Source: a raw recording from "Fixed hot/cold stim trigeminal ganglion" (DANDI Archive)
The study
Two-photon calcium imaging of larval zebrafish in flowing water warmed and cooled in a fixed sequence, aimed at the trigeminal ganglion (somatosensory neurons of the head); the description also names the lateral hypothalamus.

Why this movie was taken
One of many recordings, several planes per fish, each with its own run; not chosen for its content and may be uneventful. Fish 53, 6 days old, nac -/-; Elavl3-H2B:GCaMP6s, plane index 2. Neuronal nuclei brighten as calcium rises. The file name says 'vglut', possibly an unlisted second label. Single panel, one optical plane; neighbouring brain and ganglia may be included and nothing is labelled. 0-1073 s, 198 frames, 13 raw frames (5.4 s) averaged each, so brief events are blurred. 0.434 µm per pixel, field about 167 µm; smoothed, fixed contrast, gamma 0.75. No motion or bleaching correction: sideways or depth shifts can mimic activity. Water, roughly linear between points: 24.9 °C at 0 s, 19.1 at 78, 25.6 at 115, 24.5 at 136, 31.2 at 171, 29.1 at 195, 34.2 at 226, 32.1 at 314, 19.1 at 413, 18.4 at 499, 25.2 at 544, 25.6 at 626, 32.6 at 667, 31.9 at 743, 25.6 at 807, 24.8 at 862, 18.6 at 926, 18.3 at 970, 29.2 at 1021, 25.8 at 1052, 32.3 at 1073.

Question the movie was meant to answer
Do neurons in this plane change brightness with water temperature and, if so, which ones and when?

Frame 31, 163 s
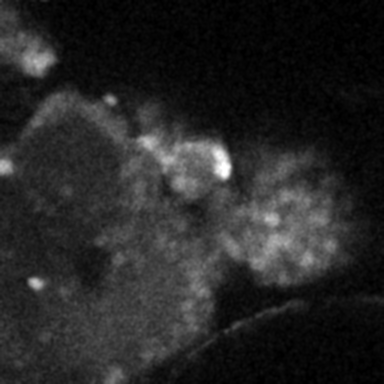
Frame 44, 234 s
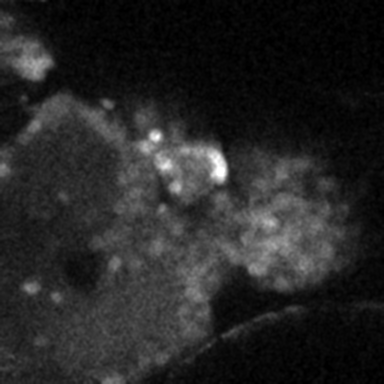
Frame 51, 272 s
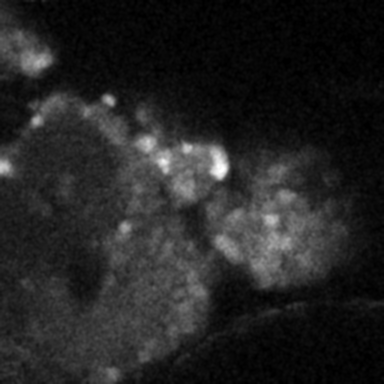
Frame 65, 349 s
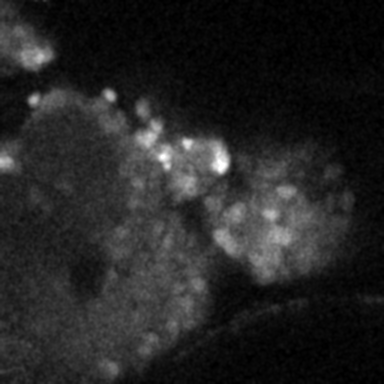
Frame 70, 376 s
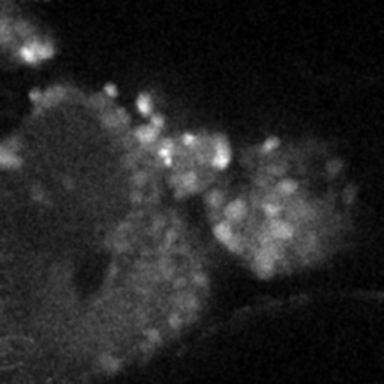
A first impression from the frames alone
Near-synchronous ganglion bursts occur only in warm water, with returning members. At 163, 191, 643, 697 and 1013 s at least four to six nuclei brighten together for one averaged frame. The ganglion mean rises 4-13% above its neighbours while the brain does not rise, and the water is at or above 28.8 °C each time. Several of the same nuclei return at 191, 697 and 1013 s. No sustained response follows, even at 34 °C, which is unlike a simple level-coding heat population. Struggling that stimulates the skin, activity of nociceptors summed by movement, or a heat-lowered firing threshold could each do this. Another recording burst at 23-27 °C, so heat is not required.

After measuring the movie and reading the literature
Warm water brings brief shared bursts in ganglion
In two larval fish (a third gave only one clean case), several nerve cells of a ganglion beside the brain brightened together for about five seconds, almost only in warm water (28 of 30 times), and about half of these moments also showed a brief tissue shift, so the fish's own movement is the likeliest but untested cause.

The trigeminal ganglion holds the neurons that sense touch, heat and irritants on a larval fish's head. In this recording several nuclei of the large lateral ganglion brightened together at 163, 191, 643, 697 and 1013 s. The ganglion rose 6-13% above neighbouring frames, against noise of 0.7%, while the brain changed by at most 1.4%. Three smaller events obey the same rule, and all eight came at 28.8 °C or more. Membership partly returns: the 191 and 697 s bursts share four of six nuclei, though some events share almost none. The first reader's observation stands; its claim of no sustained warm response cannot be judged, because depth drifts with temperature.

The effect repeats in four of five further movies. In all, 28 of 30 events came at 28.5 °C or more, where about 10 were expected. Fish 53 and 50 supply 29 of the 30; fish 79 gives one clean event and, with a looser detector, no clear warm preference (5 of 11).

Averaging 13 raw frames could not make one ganglion brighten alone, but it could make cells firing seconds apart look simultaneous. Focus shift is unlikely: residuals are mostly positive, poorly explained by drift, and leave a decaying tail. The same measure exposes real whole-field jumps in fish 79.

What drives the bursts is not tested: there is no tail record, no raw-rate timing and no paralysed fish. Movement is the favoured inference, at about even odds. Brain displacement exceeded threshold in 15 of 28 warm bursts against 29 of 256 other warm frames, and a slope-matched rank test agrees (p = 0.0002; p = 0.02 in this movie alone). One burst in 24 °C water came with displacement and resembled that movie's warm burst (r = 0.71), so heat is not required.

Several measurements go against movement. Thirteen of 28 warm bursts, and six of eight in this movie, show no clear displacement. Of 91 high-motion frames only 17 are bursts. Motion did not correlate with ganglion rise across all warm frames. High-motion frames are commoner on warm plateaus in fish 53 and 50 but not in fish 79. Heat-driven sensory volleys that precede escape remain open.

The record reports no results, and no source paper was found. The nearest paper opened, PMC10423815, describes strong unexplained spontaneous trigeminal transients in paralysed larvae. New here are the warm timing, the returning shared membership and the partial link to displacement. Movement-linked sensory activity is a familiar kind of phenomenon.

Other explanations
A. Heat-driven nociceptor or warm-afferent volleys that come first and may trigger escape (about 27%). Seen for: 0.87-1.32 events per minute above 28.5 °C against 0 below 22 °C and 0.07 at 22-26 °C; 13 of 28 warm bursts lack clear displacement; warming ramps are favoured (13 events in 85 rising warm frames, 11 in 135 flat, 4 in 115 falling). Against: the same ensemble fired once at 24 °C with motion; rate does not climb from 28.5-31 to 31-33 °C (0.92, 0.87 per minute).
B. Intrinsic or efferent-driven bursting made commoner by warmth, no movement needed (about 16%). For: PMC10423815 reports strong spontaneous trigeminal transients in paralysed larvae; bursts without displacement. Against: the motion association.
C. Motion or depth artefact with no calcium change (about 6%). For: displacement coincides with about half the bursts, and drift follows temperature. Against: residuals in the five named bursts are 83-91% positive; six slow-drift components explain 18-34% of them; the brain does not rise; a decaying tail follows; 67 of 74 other high-motion frames give no ganglion rise above 2%. The measure does catch true whole-field jumps (fish 79 at 528 and 997 s, brain +8.0 and +9.8%).
D. Detector or display glitch (under 1%): brain and neighbouring ganglion would change too.

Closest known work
NEAREST: PMC10423815 (opened), two-photon calcium imaging of larval zebrafish cranial ganglia. Same: 'strong spontaneous calcium transients in many recordings of trigeminal afferent neurons', source and function called unclear. Differs: larvae paralysed with bungarotoxin; touch and sound, no temperature series; no synchrony or returning ensemble in the passages read. Left as new: the warm-water timing, the shared and recurring membership, and the partial link to tissue displacement.
PMC4179717 (opened): embryonic zebrafish spinal CoPA interneurons are shunted during self-generated movement. Same theme; central, spinal, embryonic, no heat.
PMC8530527 (opened): reafference and corollary discharge in the zebrafish lateral line. Same: movement-linked afferent activity; other organ, no heat.
Leads from memory only: a brain-wide heat-circuit paper in larval zebrafish and a TRPV1 heat-locomotion paper; the ids tried were not in the open collection, so not tested.

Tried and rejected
Depth shift tested by projecting burst residuals on slow-drift components: mostly unexplained, though 1.2 px smoothing, resizing and 13-frame averaging can hide a sub-frame depth jump. Averaging cannot create a ganglion-only rise, but it makes events up to about 5 s apart look synchronous, so 'synchronous' means within one 5.4 s frame. Image-sharpness loss as a movement sign: no consistent change. Rank correlation of motion with ganglion rise over all warm frames: not significant in any movie. Two fish 79 events rejected as whole-field jumps; keeping them and using a brain-subtracted detector still gives 32 of 36 warm. The first pooled test used the main movie's temperature trace; each movie's own trace gives the same 28 of 30. Ganglion boxes were drawn by eye; identity as trigeminal rests on the record, not on a marker. The 4 MAD motion threshold is arbitrary, but the rank test does not use it.

